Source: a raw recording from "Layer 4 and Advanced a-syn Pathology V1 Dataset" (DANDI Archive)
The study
Alpha-synuclein preformed fibrils, which seed Lewy-like aggregates, were injected into mouse primary visual cortex (V1), and neuronal calcium was imaged there in vivo months later. The collection follows layer 4 activity at 3-6 months and, in another mouse line, advanced pathology.

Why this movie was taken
It is one of many runs, not chosen for its content. Live Scnn1a-Cre:GCaMP8s mouse 1805, 6 months after injection; whether it received fibrils or was a control is not stated. The run is labelled DG, read as drifting gratings; stimulus times are not stored. Two-photon GCaMP8s, mainly in layer 4 excitatory neurons, brightens when they fire; it does not label aggregates. Left: fluorescence. Right: dF/F in the same field against each pixel's 30th percentile in this clip, 0% (black) to +77% (white); fine speckle is noise, embossed edges are tissue motion. The clip has 150 frames, 0 to 59.6 s, 0.4 s apart, each averaging 4 raw frames (10 Hz; raw frames 799-1398 of 1500), so fast events are blurred. Frames were rigidly aligned (largest shift 8 px) and smoothed; contrast is fixed. Scale not recorded; orientation may be rotated or mirrored.

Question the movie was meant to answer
Which labelled cells, if any, change in fluorescence during the visual stimulation run, when, and are changes isolated or shared across the field?

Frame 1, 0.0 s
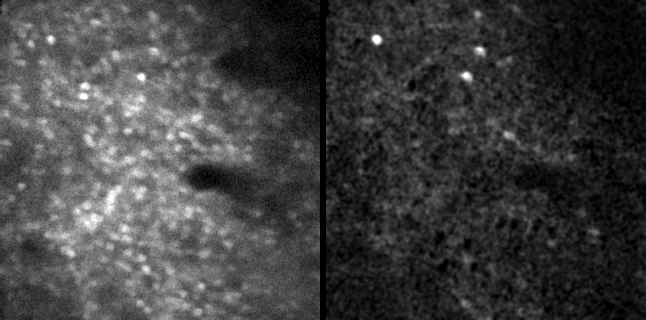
Layer 4 excitatory neurons of mouse V1 fill much of this field as small, closely packed somata in a glowing neuropil of dendrites and axons. In normal V1, they receive visual input from the thalamus and, along with recurrent excitation and local inhibition, relay it to other layers. When a neuron fires, calcium enters through voltage-gated channels and binds GCaMP8s, so its fluorescence outlasts the spikes. The dark gaps without labelled cells are probably blood vessels or their shadows. The run probes which neurons respond, probably to drifting gratings, for which V1 cells are often orientation-selective. Fibril-seeded synuclein could disturb such activity, but this mouse's treatment is unknown and aggregates are invisible here.

At this moment activity is sparse. Three separated neurons are well above their own baselines, and a few others, including one near the central vessel-like gap, are weakly raised, while most of the population stays near baseline. Resting brightness is a poor guide to firing: one of the brightest pair of somata is black in dF/F, so its brightness probably reflects high indicator expression or steadily high calcium. The active cells were already elevated when the clip began, so their onset, and any link to a stimulus, cannot be judged.

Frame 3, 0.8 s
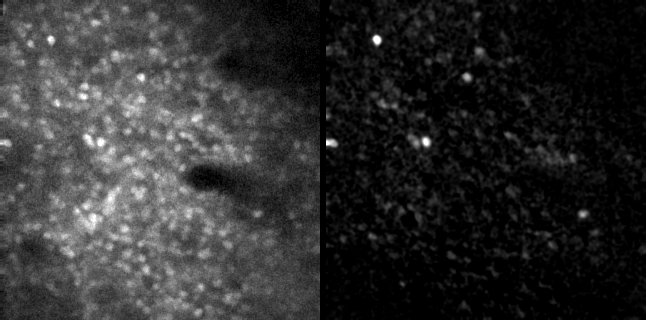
Activity passes from one small set of layer 4 neurons to another, rather than spreading across the population. Near the middle-left of the field, one of two adjacent somata begins rising by 0.4 s and is strongly active by 0.8 s, while its neighbour rises only weakly. A neuron beyond the central vessel-like gap and another at the field's left edge also switch on, although the edge cell is cut off and so less certain. Meanwhile two of the three initially active neurons dim toward baseline, probably because firing stopped and calcium was pumped out, while the third stays high, suggesting continued firing.

The new onsets fall within the same 0.4 s step in widely separated cells, so they could share an input, such as a grating both prefer, but chance is equally possible without stimulus times. The diffuse neuropil signal also falls across the field, through reduced network activity or a slight focal shift from brain motion.

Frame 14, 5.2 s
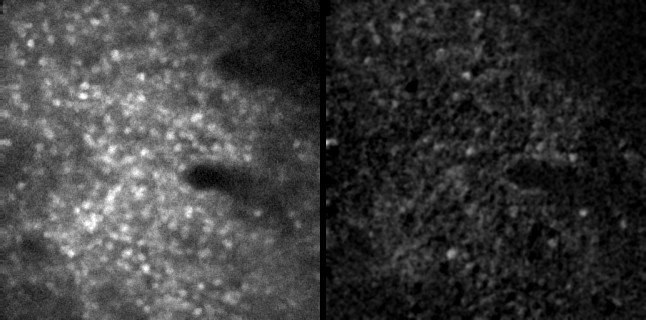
The layer 4 neurons that were active earlier fall quiet one by one, each on its own schedule. The middle-left soma fades steadily and is near baseline by 3.2 s, whereas the upper-left neuron stays strong until about 2.0 s, falls to roughly half by 3.2 s and is still clearly raised at 4.8 s. Calcium extrusion and unbinding from GCaMP8s explain such falls. Because this indicator usually decays within a second after brief firing, the slower fades probably include some continued spiking. The neuron beyond the central gap stays moderately raised throughout, so cells that switched on together do not share an offset. Two other somata, one below the bright upper-left pair and one toward the right edge, rise to a moderate level around 2.0 s and fade.

At 3.6 s the field looks nearly silent, but the whole image darkens in that frame and several of the same cells are bright again at 4.0 s, so this is not a true shutdown. The left-edge cell is among those that recover, and by 4.4 s a neuron beside the fading upper-left cell brightens briefly. By 5.2 s a single soma in the lower field is raised. The diffuse rise at 5.2 s comes with embossed texture and an outlined vessel, so slight brain motion or a focus change probably contributes, and it is weak evidence for shared activation.

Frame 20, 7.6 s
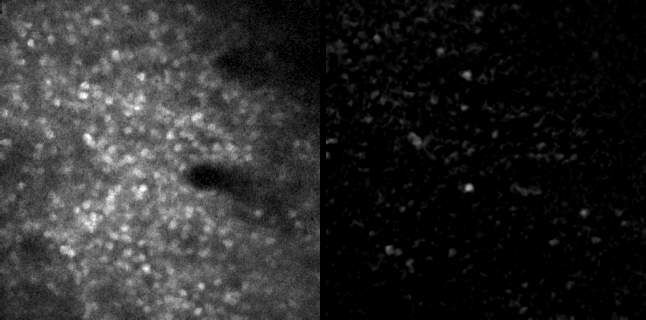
A new small group of layer 4 neurons takes over as the earlier ones drop out, so activity still rotates among sparse cells. The lower-field soma raised at 5.2 s is near baseline by 6.0 s, and the left-edge cell stays strong until 6.0 s, then fades. Meanwhile a cluster near the lower left builds from about 5.6-6.0 s, peaks at 6.8 s and declines. A neuron left of the central vessel-like gap appears faintly at 6.0 s, is strong by 6.4 s, peaks near 7.2 s and remains raised. Rises over several steps suggest repeated spiking that adds calcium faster than it is cleared, rather than one brief burst.

The cluster's near-synchronous rise may reflect shared thalamic or recurrent input, although overlapping out-of-focus signal could exaggerate it. The diffuse signal flickers, then drops field-wide at 7.6 s, leaving a vessel-edge outline; brain motion probably contributes. The neuron left of the gap stands out through these swings, so its response is more convincing.

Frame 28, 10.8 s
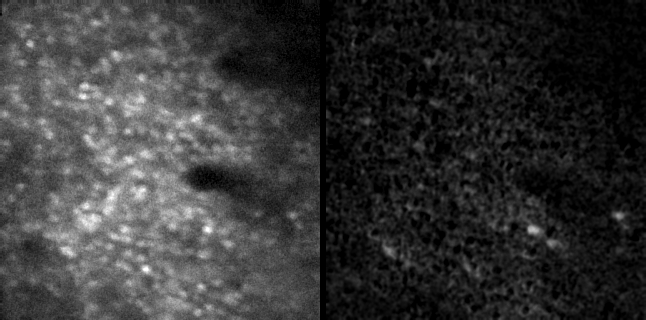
Activity keeps moving between sparse layer 4 neurons, with no sign of a population-wide response. The neuron left of the central vessel-like gap loses most of its signal between 7.6 and 8.0 s and stays weak when the field brightens at 8.8 s, so its firing probably slowed or stopped and calcium was cleared. A nearby soma, faint at 8.0 s, builds to a moderate level at 9.2-9.6 s and falls back by 10.4 s. A neuron near the right edge follows a similar course, perhaps through shared input, but brightens again at 10.8 s.

Below the gap, another neuron rises weakly at 9.2 s, slips back by 10.0 s, then climbs to its strongest level at 10.8 s, probably through a second and larger bout of spiking. Its neighbour's rise at 10.8 s is less secure, because somata across the field are smeared by brain motion in that frame. The same motion weakens the case for renewed lower-left activity and for a shared rise in neuropil.

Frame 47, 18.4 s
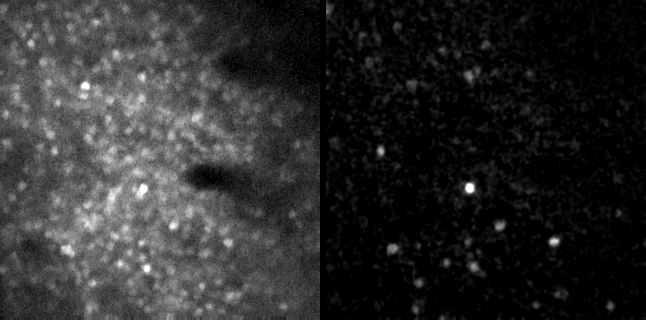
Layer 4 activity now involves more neurons, many of them strongly driven, but it remains scattered and staggered rather than a shared population response. Two upper-left neurons flare at 11.6-12.8 s, a cell at the bottom of the field peaks near 13.2 s, and a lower-field soma rises from 13.6 s, peaks at 14.8 s and stays raised for over three seconds. The neuron below the central gap dips by 12.0 s, peaks again at 13.2 s and then fades, so it probably fired in separate bouts. One of the bright upper-left pair rises by 12.8 s, weakens, peaks near 16.0 s and fades by 18.4 s. Its high resting brightness therefore does not preclude responsiveness.

The lower-left group brightens from about 14.0 s to a peak near 17.2 s, in sharper frames than at 10.8 s, which strengthens the case for recurrent firing there. A left-side soma climbs alongside it and peaks at 18.0 s. Repeated drive by a preferred grating is possible, as is spontaneous firing.

The soma left of the gap, which was active near 7.2 s, now jumps from weakly raised to almost the top of the display range between 17.6 and 18.0 s and is saturated by 18.4 s, probably through a strong spike burst. Several other cells are moderately active while the neuropil is dark, so a field-wide brightening cannot explain them.

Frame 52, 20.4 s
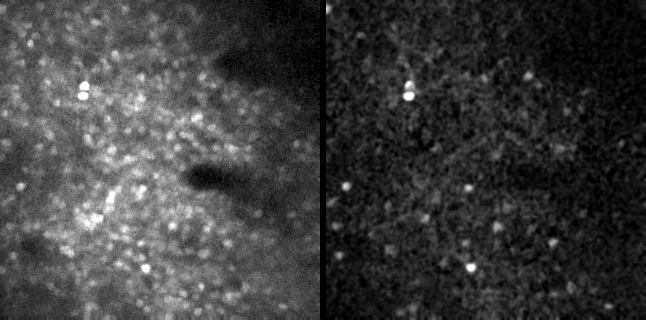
The layer 4 population hands activity on again: the burst left of the central gap winds down while separate neurons switch on. That soma stays at or near the top of the display range until 19.6 s, then dims in two steps and is still clearly raised at 20.4 s. A plateau of about a second and a half outlasts what GCaMP8s would show after one brief burst, so spiking probably continued. A left-edge neuron climbs from 18.8 s to a peak at 20.0 s. A lower-field soma, moderately raised since about 17.6 s, climbs from 19.6 s to near saturation at 20.4 s, consistent with a renewed bout.

Between 20.0 and 20.4 s, both members of the bright upper-left pair jump, the lower one most. Their separate peaks favour coactivation, perhaps from shared input, although light from one could contaminate the other. The neuropil also rises across the field in that step, so motion, focus or weak network drive may contribute, but this rise is far too small to explain the pair's jump.

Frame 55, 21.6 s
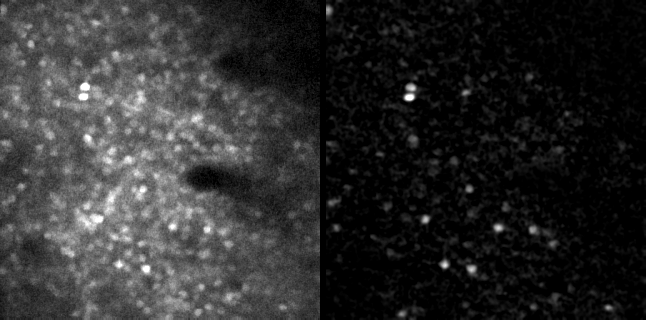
Several separated layer 4 neurons join the active set almost together with the bright pair, making this the clearest candidate so far for shared input. A lower-left soma, one neuron below the central gap, a neighbour of the active lower-field soma and a cell to the right of the bright pair all begin rising by 20.4 s and are strong by 20.8 s, when a second neuron below the gap also brightens. A grating they prefer, or recurrent excitation among them, could explain this. They remain a small minority, and coincidence is possible without stimulus times.

Their time courses then diverge. The lower-left cell and the one beside the pair weaken by 21.6 s, whereas the lower-field neighbour and the two below the gap stay raised. The bright pair also stays high, probably through continued spiking, while the left-edge neuron falls close to baseline. The neuropil dims field-wide by 21.6 s, so the small declines at that step may be partly background, but the cells still raised cannot be explained by field-wide brightening.

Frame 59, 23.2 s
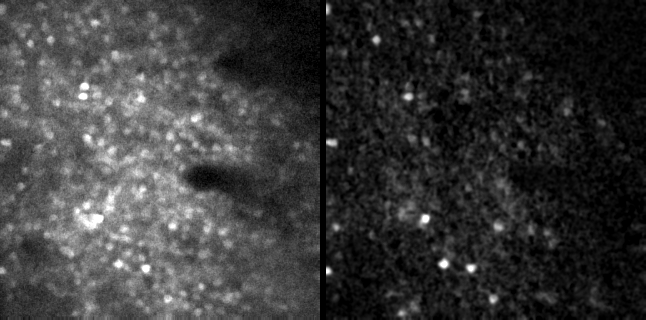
The group of layer 4 neurons that came on together at 20.4-20.8 s breaks up, and a second scattered set takes over. The two neurons below the gap fade through 22.8 s, and the bright pair winds down unevenly, the upper member to a weak level while the lower stays raised. The two lower-field neighbours remain strongly active, so they probably keep spiking. If a common input started this group, it did not set a common duration; differences in tuning, adaptation or local inhibition could explain that.

An upper-left neuron, apparently the one already active when the clip began, switches on again at 22.8 s and holds to 23.2 s. By 23.2 s the lower-left soma rebounds after a steady decline, probably in a new bout, while two left-edge cells and another lower-field soma brighten. The neuropil also rises at 23.2 s, through weak network drive or a focal shift, so small increases there are uncertain. The lower-left jump far exceeds it, and the upper-left onset precedes it. Most neurons stay near baseline.

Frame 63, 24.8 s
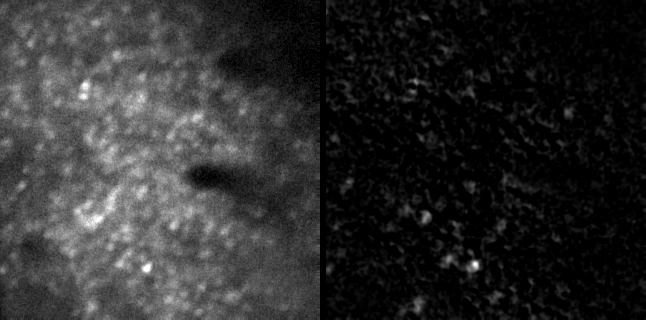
The layer 4 neurons active at 23.2 s mostly wind down, again on separate schedules. The upper-left neuron and the lower member of the bright pair weaken by 23.6 s and are faint by 24.4 s, and the left-edge cells also fade. The lower-left soma holds through 23.6 s, then declines stepwise, as expected if spiking slows while calcium is cleared. The two lower-field neighbours now separate: one fades from 23.6 s, whereas the other stays strong through 24.4 s, probably through continued firing.

A few cells join as others leave. A neuron above and to the right of the central gap jumps at 23.6 s, even as the neuropil darkens, then declines only gradually through 24.4 s, so it probably kept firing beyond one brief burst. A soma touching the fading lower-field cell and another beside the lower-left soma rise modestly by 24.4 s.

The near-silence at 24.8 s is not reliable evidence of shared shutdown, because brain motion smears somata field-wide. The persistent lower-field neuron remains visible through it, so it is probably still active.

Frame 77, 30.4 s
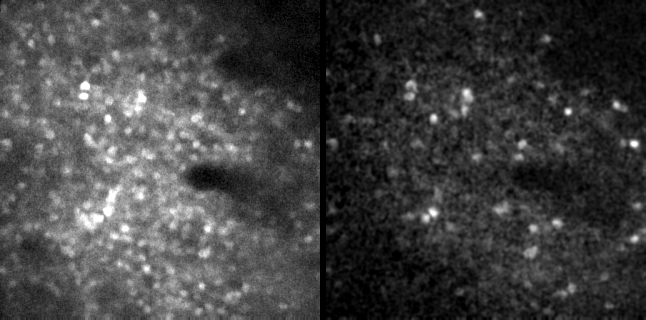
The layer 4 population moves from a lull into its broadest coactivation so far. Only a few cells stand out in sharp frames at 26.0-26.4 s, so the quiet was at least partly real, and the persistent lower-field neuron loses most of its signal by 26.0 s.

Activity then builds in the upper half. The neuron above and to the right of the gap that fired at 23.6 s never returns fully to baseline; it peaks near 26.8 s, weakens and is strong again from 28.8 s. An upper-middle group strengthens from 26.8 to 29.6 s, when two nearby cells are also active. One right-edge cell brightens moderately around 27.6 s, and its neighbour nearer the margin takes over from 29.6 s. Motion blur at 28.4 s makes the dips there uncertain.

By 30.4 s the lower-left pair, several neurons around and below the gap, the bright upper-left pair and more right-edge cells have joined. Shared visual, recurrent or arousal-related drive is plausible. Neuropil also rises while somata stay sharp, which fits network input, although a change in focus or collected light could contribute. Most somata still do not stand out.

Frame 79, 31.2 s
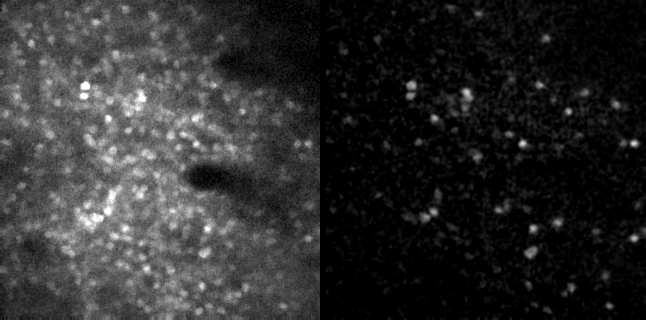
The broad layer 4 coactivation outlasts the rise in diffuse signal, so it was not simply a field-wide brightening. The neuropil eases at 30.8 s and falls sharply by 31.2 s, yet the bright upper-left pair, the upper-middle group, the right-edge cells and several neurons below the gap still stand out. Spiking probably continues in many of them, although calcium lingering from earlier spikes could contribute. The neuropil fall may mean that shared synaptic drive is waning, but a change in focus or collected light is also possible.

Membership still changes. Just above the gap, one neuron already on at 30.4 s strengthens at 30.8 s and stays bright, its neighbour brightens and then weakens, and a third soma closer to the gap fades. The upper-left pair and two neurons below the gap also strengthen at 30.8 s against the falling background, which favours real firing. A neuron farther up and to the right also joins. The lower-left pair dims by 31.2 s, but some of that drop may be background. A common input could have recruited this set, with local inhibition and tuning shaping each cell's duration.

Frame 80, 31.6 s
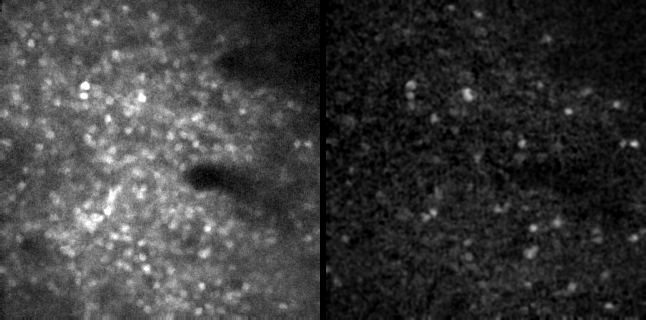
The broad layer 4 coactivation is winding down, with members leaving at different rates. The upper-left pair, the neuron just above the gap and several upper-right cells dim between 31.2 and 31.6 s even as the neuropil brightens, so a darker background cannot explain their fall. Their spiking has probably slowed, letting calcium clear. An upper-middle cell, the right-edge pair and a neuron below the gap hold up better, probably through continued firing. Two somata in the lower middle of the field rise only modestly, so their recruitment is tentative.

The quick neuropil rebound weakens the earlier suggestion that its fall marked waning synaptic drive. The field brightens by about 8%, including over the vessel-like gap, while somata stay equally sharp. That pattern fits a shared change in collected light, perhaps with scattered neuropil signal, at least as well as synaptic input, and it gives no clear sign of a focal shift. The uneven losses among neurons suggest that no common offset ended the episode.

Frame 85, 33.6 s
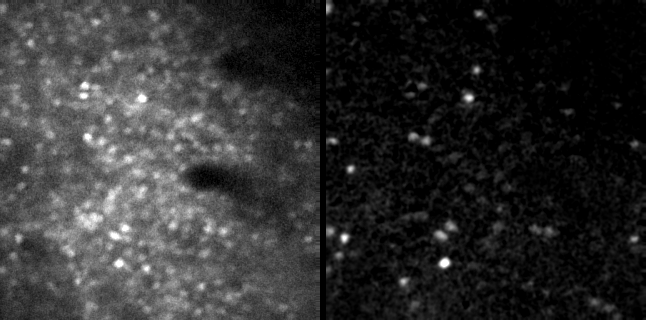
The broad coactivation gives way to a new set of layer 4 neurons, mostly in the left half of the field, whose onsets are staggered over about 1.5 s. A left-edge cell, a cell near the lower-left margin and one member of a middle-left pair switch on by 32.0 s, and the margin cell strengthens by 32.4 s. One of the two lower-field neighbours that fired at 20.8-23.2 s then goes from near baseline to the top of the display range by 32.8 s and stays there, probably through a strong, sustained burst. By 33.2 s the second member of the middle-left pair, a lower adjacent pair and another lower-left soma have joined; the middle-left pair is already weakening at 33.6 s, while the lower pair holds.

The upper-middle neuron bridges both episodes: it surges at 32.0 s and remains strong, so it probably fired again rather than merely clearing calcium slowly. Most upper-right and right-edge cells fade, though background darkening there may exaggerate their loss. Motion blurs 32.8 s, but the new somata remain bright in sharper frames against darker neuropil, favouring real firing. A different stimulus or local recurrent drive could explain this turnover.

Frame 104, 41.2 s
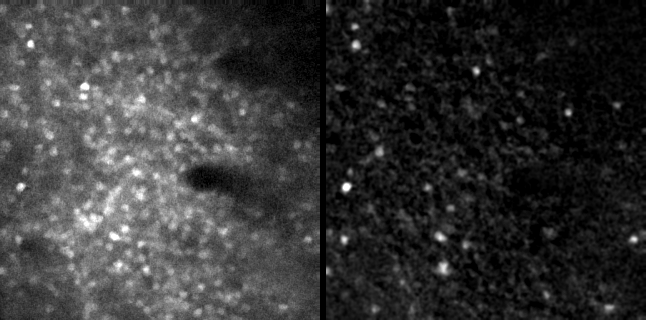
The mostly left-sided layer 4 set is joined by cells across the field before falling into a lull, and by 40.0 s part of it fires again alongside new recruits. The strong lower-field soma stays saturated through 36.0 s, probably through continued spiking. From 36.8 s the brightest point there is displaced and the outline becomes irregular, so a touching neighbour probably takes over. Between 34.8 and 37.6 s a lower-left soma, a neuron just above the gap, another to its right, a right-side cell and two at the bottom of the field peak at different times. Brain motion is at its worst in this stretch, with strong blur at 36.4 s and local tissue distortion, so the breadth of this activity is less secure than the individual bright somata.

Activity is low by 38.4-38.8 s. At 39.6 s the lower adjacent pair and the lower-left margin cell rise together, as they were together at 33.6-34.8 s. Two upper-left neurons and a left-edge cell also switch on. They remain bright at 40.0 s when the neuropil is dark again, which favours real firing. The repeated pairing suggests shared tuning or recurrent coupling, but two episodes cannot exclude chance. By 41.2 s the pair's upper member has faded while the left-edge cell strengthens, so durations again differ.

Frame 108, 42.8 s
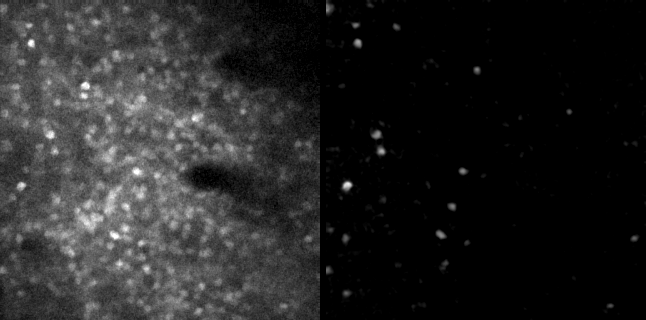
Layer 4 activity changes hands again, and the neurons that stay bright do so while diffuse signal sinks across the whole field. Two vertically adjacent left-side somata, different cells from the lower pair that fired at 40.0 s, become active together: the lower one is already raised at 41.2 s, and the upper joins between 41.6 and 42.0 s. Both then hold to 42.8 s. The lower one also fired around 15-20 s, apparently without its partner, so the two are not always active together. A soma left of the central gap climbs from 41.6 s, peaks at 42.0 s and fades, resembling a brief burst.

The strong left-edge neuron dips, then rebounds at 42.8 s against the darkening background, which favours renewed spiking. A lower-field soma fades steadily, probably as calcium clears, while the lower member of the earlier pair, just above it, holds until 42.4 s.

The neuropil falls steadily over several steps with somata still sharp, which could reflect waning network input, though slow focal drift is possible. It also exaggerates the smaller declines, including the right-edge cell's.

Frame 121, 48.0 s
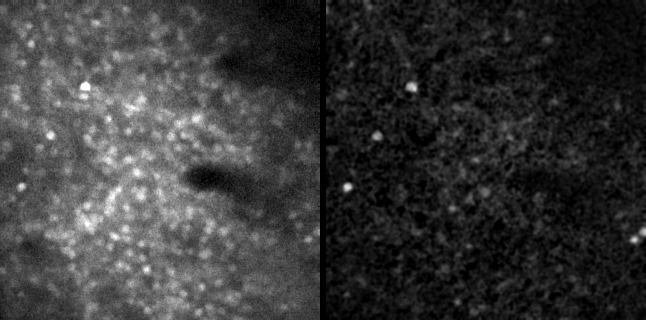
The neurons that held on through the earlier darkening fire harder and then drop out one by one. By 43.2 s both members of the left-side pair and a soma below and left of the gap jump from moderate levels to saturation, and they stay there at 43.6 s when the background darkens again, so field-wide brightening cannot explain them. The lower member of the earlier lower pair surges with them. A shared input, such as a preferred grating, or recurrent drive is plausible. The left-side pair's lower member fades by 46.4 s, while the upper stays saturated until then, probably through sustained spiking.

As the soma near the gap winds down, the left-edge neuron rebounds to a peak near 47.2 s and two adjacent right-edge cells switch on by 46.4 s, staying bright. By 48.0 s the upper member of the bright upper-left pair is active again. Neuropil rises field-wide then with few somata standing out, so weak synaptic input or a focal shift fits better than broad recruitment.

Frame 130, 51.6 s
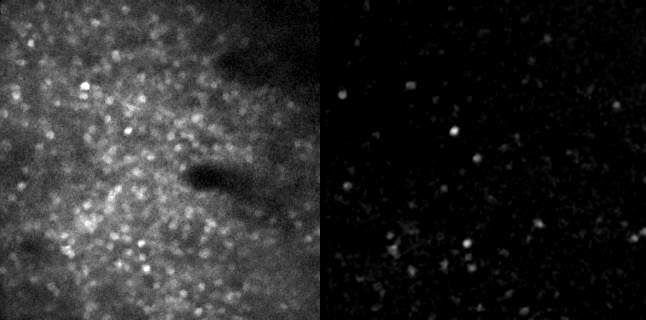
Layer 4 activity moves from the lingering edge and upper-left neurons to a few central and lower-field cells. The left-edge neuron and a soma above it lose most of their signal by 48.8 s and stay weak when neuropil brightens again, so their firing probably slowed. A different left-edge neuron, farther up, rises from 48.4 s, peaks near 50.4 s and then declines. The upper-left bright cell fades more gradually, while the right-edge pair stays strong until about 50.4 s, then dims.

A soma above and left of the central gap rises by 48.8 s, saturates at 49.2 s and stays bright through 51.2 s, probably through sustained spiking. One nearer the gap is clear by 50.4 s. A lower-field neuron, the same one that was active around 15 s, emerges at 49.6 s and is strongest at 50.8-51.2 s. These staggered onsets argue against one synchronous volley, although a lasting stimulus could recruit cells at different latencies.

Neuropil swings repeatedly, with embossing at 49.6 s, so motion or focus probably contributes. At 51.6 s the new cells still stand out against dark neuropil, favouring real activity, though some of their dimming may be shared background loss.

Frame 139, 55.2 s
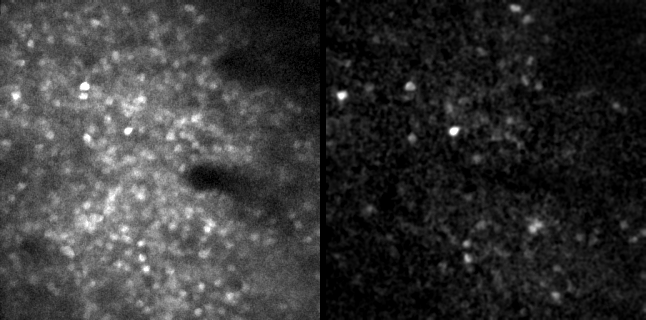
The layer 4 population quiets and then fires again, with returning neurons and new recruits active together. The soma above and left of the gap dims from 51.6 to 52.4 s, falls further even though the neuropil is brighter at 52.8-53.2 s, and is weak through 54.4 s, so its firing probably slowed. The lower-field neuron lasts longer, fading from 53.6 s. Brief activity overlaps these declines: a neuron below and right of the gap peaks at 53.2 s and remains strong as the neuropil darkens at 53.6 s, and one below the bright upper-left pair peaks near 54.0 s against dark neuropil.

By 55.2 s the soma above the gap saturates again, probably through a fresh burst. The upper left-edge cell, which dipped to a low level at 52.4 s and recovered by 53.2 s, strengthens too. The pair's upper member rebounds, the site below and right of the gap brightens again, and a soma just below the fading lower-field neuron joins, as do cells at the upper margin. Neuropil rises as well, so shared input is plausible and small increases are uncertain, but the strongest jumps far exceed it.

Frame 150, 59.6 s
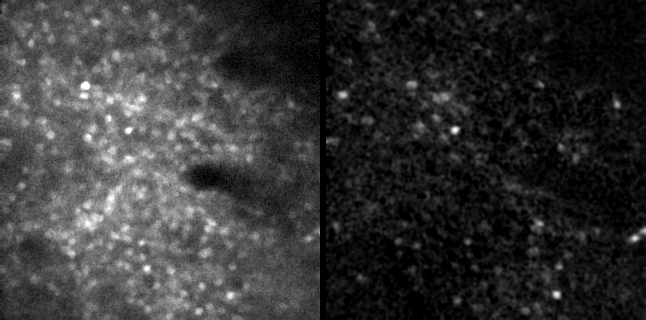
A few layer 4 neurons sustain their activity to the end of the clip while others come and go around them. The soma above and left of the gap stays saturated through 58.4 s and is still strong at 59.6 s. The upper left-edge cell also persists, though weaker. Because both outlast the neuropil falls at 56.8 and 58.8 s, continued spiking is likelier than background change or slow calcium clearance. The bright pair's upper member is less steady: it dips with each of those falls and partly recovers, so background contributes more to its changes.

The site below and right of the gap peaks around 56.0 s, then declines, while the right-edge pair switches on by 56.4 s. A bottom-field neuron builds to a strong, lasting signal, and one above it is active mainly at 57.6-58.8 s. Two upper-left neighbours flare at 58.0 s, resembling a brief burst. The frame at 59.6 s is about as sharp as those before it, but neuropil rebounds there, so the diffuse upper-left patch is uncertain.

Across the clip, activity is mostly sparse and staggered, with occasional partial coactivation. Without stimulus times or treatment identity, neither visual tuning nor a synuclein effect can be inferred.

